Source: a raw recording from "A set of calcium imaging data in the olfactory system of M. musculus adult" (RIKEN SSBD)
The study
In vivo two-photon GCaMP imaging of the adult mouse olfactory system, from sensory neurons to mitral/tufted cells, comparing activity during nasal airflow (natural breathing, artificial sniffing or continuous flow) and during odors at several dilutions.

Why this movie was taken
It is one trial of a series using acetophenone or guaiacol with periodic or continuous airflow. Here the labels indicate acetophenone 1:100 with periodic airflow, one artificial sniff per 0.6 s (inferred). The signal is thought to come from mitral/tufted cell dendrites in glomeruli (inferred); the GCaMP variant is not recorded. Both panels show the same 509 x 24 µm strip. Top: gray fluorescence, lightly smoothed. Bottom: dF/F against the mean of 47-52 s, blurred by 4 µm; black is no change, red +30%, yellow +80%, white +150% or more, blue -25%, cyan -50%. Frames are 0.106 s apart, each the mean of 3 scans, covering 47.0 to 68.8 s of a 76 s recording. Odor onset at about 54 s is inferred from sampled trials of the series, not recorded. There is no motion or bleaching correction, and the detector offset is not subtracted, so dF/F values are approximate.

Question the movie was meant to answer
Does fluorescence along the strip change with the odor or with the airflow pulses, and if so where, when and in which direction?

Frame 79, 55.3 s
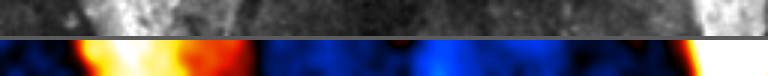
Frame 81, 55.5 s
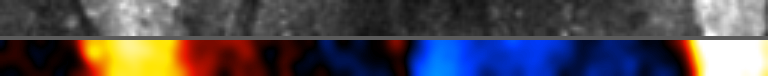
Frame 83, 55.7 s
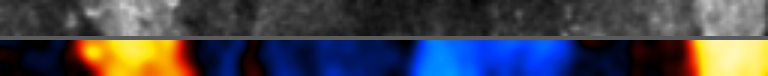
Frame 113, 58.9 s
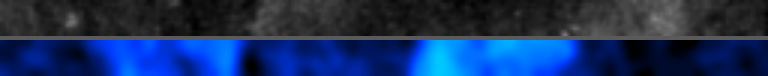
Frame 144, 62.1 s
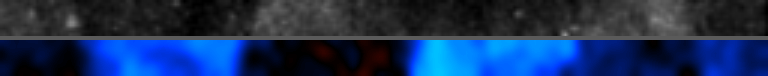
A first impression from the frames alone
Odor reversibly advances and enlarges air-locked pulses in glomeruli it does not excite. Seen in this movie per notes: the gap's swing roughly doubles and its peak moves about 0.1 s earlier from about 55.4 to 60.4 s, then returns to its old phase; tissue beyond the second territory shifts and returns too. The reversal occurs while excited glomeruli remain silent, so it is a separate effect from the silence. Inference: inhibition renewed with each odor-laden sniff may cut off the late part of the pulse, or weak odor excitation may add an early component. The second would mean these glomeruli are not truly unexcited. A shift of one frame is at the sampling limit but recurs over many cycles.

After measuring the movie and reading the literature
Odor rhythm shifts airflow pulses in bystander glomeruli
In parts of the smell center that acetophenone does not strongly excite, the small calcium pulses that follow each puff of air came 0.1-0.2 s earlier while the odor was on, close to the timing that odor pulses produce by themselves, and largely went back afterwards.

No blank-valve trial, airflow trace, unaveraged scan or drug test exists here, so the cause of this effect is untested. What is seen is firm, within one strip of tissue.

Each bystander region pulses with the artificial sniff at its own time in the 0.6 s cycle. During acetophenone the gap strip's pulse doubles, from 0.10 to 0.21 dF/F, and peaks about 0.12 s earlier, then returns. The left strip, which the first reader did not list, advances about 0.2 s. Cycle by cycle, 32 of 32 acetophenone cycles in gap and left are more than 60 ms early, across two trials, and 0 of 32 guaiacol cycles are. Tissue beyond the second territory also advances (15 of 16 cycles), but its pulses shrink, and 16 of 24 later cycles are still early. The first reader's 'enlarges' and 'reversibly' therefore hold for the gap only in part: in movie 28 its amplitude stays raised after odor. Display transform and scan averaging do not produce the shift.

The sister trials bear on the cause. Guaiacol, on the same schedule and with strongly excited neighbors, gives no advance, which argues against a general valve or pressure effect. With continuous airflow there is no rhythm before odor, yet during acetophenone gap and left pulse at 0.6 s around a lowered mean, in 2 of 2 trials. These odor-only pulses peak about 0.4 s after odor onset, nearly where the pulses under airflow plus odor peak. I infer that an odor-locked component adds to, or replaces, the airflow-locked one in these two strips. This account fails for the region beyond, whose odor-only pulse is weak and differently timed.

Addition and replacement cannot be told apart. The sum at measured sizes is too small and too late, but a doubled odor pulse comes close in some cases, and pulsed flow might well deliver more odor per pulse. The timing of gap and left merges during acetophenone, but it also narrows with guaiacol, so I do not claim a general convergence.

The reader proposed renewed inhibition or weak excitation. In the gap, deep troughs and a late first drop favor suppression renewed each cycle; the in-phase peaks and the late peak growth speak for some excitation. The left strip rises before it dips, so it is not unexcited. Inhibition between glomeruli, reduced sensory input and reduced glutamate drive are not separable; PMC8059884 favors reduced drive.

The nearest paper opened, PMC7378796, reports odor-advanced mitral firing during excitation; the likely source paper, unread, is titled for odor phase coding on a mechanosensory rhythm. What remains is a new case: an advance in weakly excited strips, matched by an odor-only rhythm under continuous flow. Six movies, one field of view, probably one animal.

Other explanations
1. Airflow or pressure change when the odor valve opens, about 5%. For: no trace or blank. Against: 0 of 32 guaiacol cycles shift in gap and left; regions shift by different amounts; odor-locked pulses appear without pulsed airflow. An acetophenone-line-only flow fault is not excluded.
2. Bleed or out-of-focus light from excited territories, about 5%. For: gap and left pulse nearly in phase with the excited right territory (0.36-0.42 s). Against: guaiacol excites the right territory as strongly at onset without a shift; with acetophenone its modulation falls 0.20 to 0.08 while the gap's grows 0.18 to 0.24.
3. Weak excitation riding on steady suppression, about 30%. For: the in-phase peaks, the left strip's early rise, left peaks standing above its level just after odor, late gap peaks of +0.17 to +0.19. Against in the gap: little early rise (at most +0.10) and troughs below the post-odor level.
4. Suppression of sensory neurons or of glutamate drive rather than lateral inhibition: not separable here; PMC8059884 favors reduced drive.
5. Linear addition with a doubled odor pulse: open for gap and left, fails beyond the second territory.
6. Noise or frame sampling: rejected by cycle counts in a check.

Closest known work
Nearest opened: PMC7378796: mitral cells fire earlier in the sniff during excitatory odor responses (269 to 207 ms) and tufted cells show early inhalation-linked hyperpolarization. Same: odor advances sniff-locked timing. Differs: single cells, tied to excitation, no separation of airflow from odor pulses. What is left as new: the advance in weakly excited or suppressed strips, with an odor-only rhythm under continuous airflow showing nearly the same phase.
PMC3432043 (passages): odor creates respiration-locked oscillations, including negative ones, read as rhythmic inhibition from neighbors. Rat, intracellular; no continuous-flow comparison in the passages read.
PMC6597857 (passages): artificial inhalation imaging; sparse inhalation-linked odor suppression, and suppression by clean air.
PMC8059884 (passages): suppressed mitral/tufted signals usually go with reduced glutamate.
PMC13116878 (passages): airflow-driven basal activity; reports Iwata 2017 as finding airflow-responsive mitral dendrites in 80% of glomeruli.
Not open: Economo 2016 (PMC6474342), Iwata 2017.

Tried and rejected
Uniform airflow delay. Loss of bleed-through from the second territory (silent after odor too, yet gap phase returns). Horizontal motion, duplicate frames and saturation, display transform and 3-scan averaging. Linear sum at the measured odor size; with free odor size it could not be rejected outright. My earlier claims that airflow is overridden and that all bystanders converge were withdrawn after a check. Uniform 'enlargement'. Pure inhibition everywhere. First script failed on a missing module.

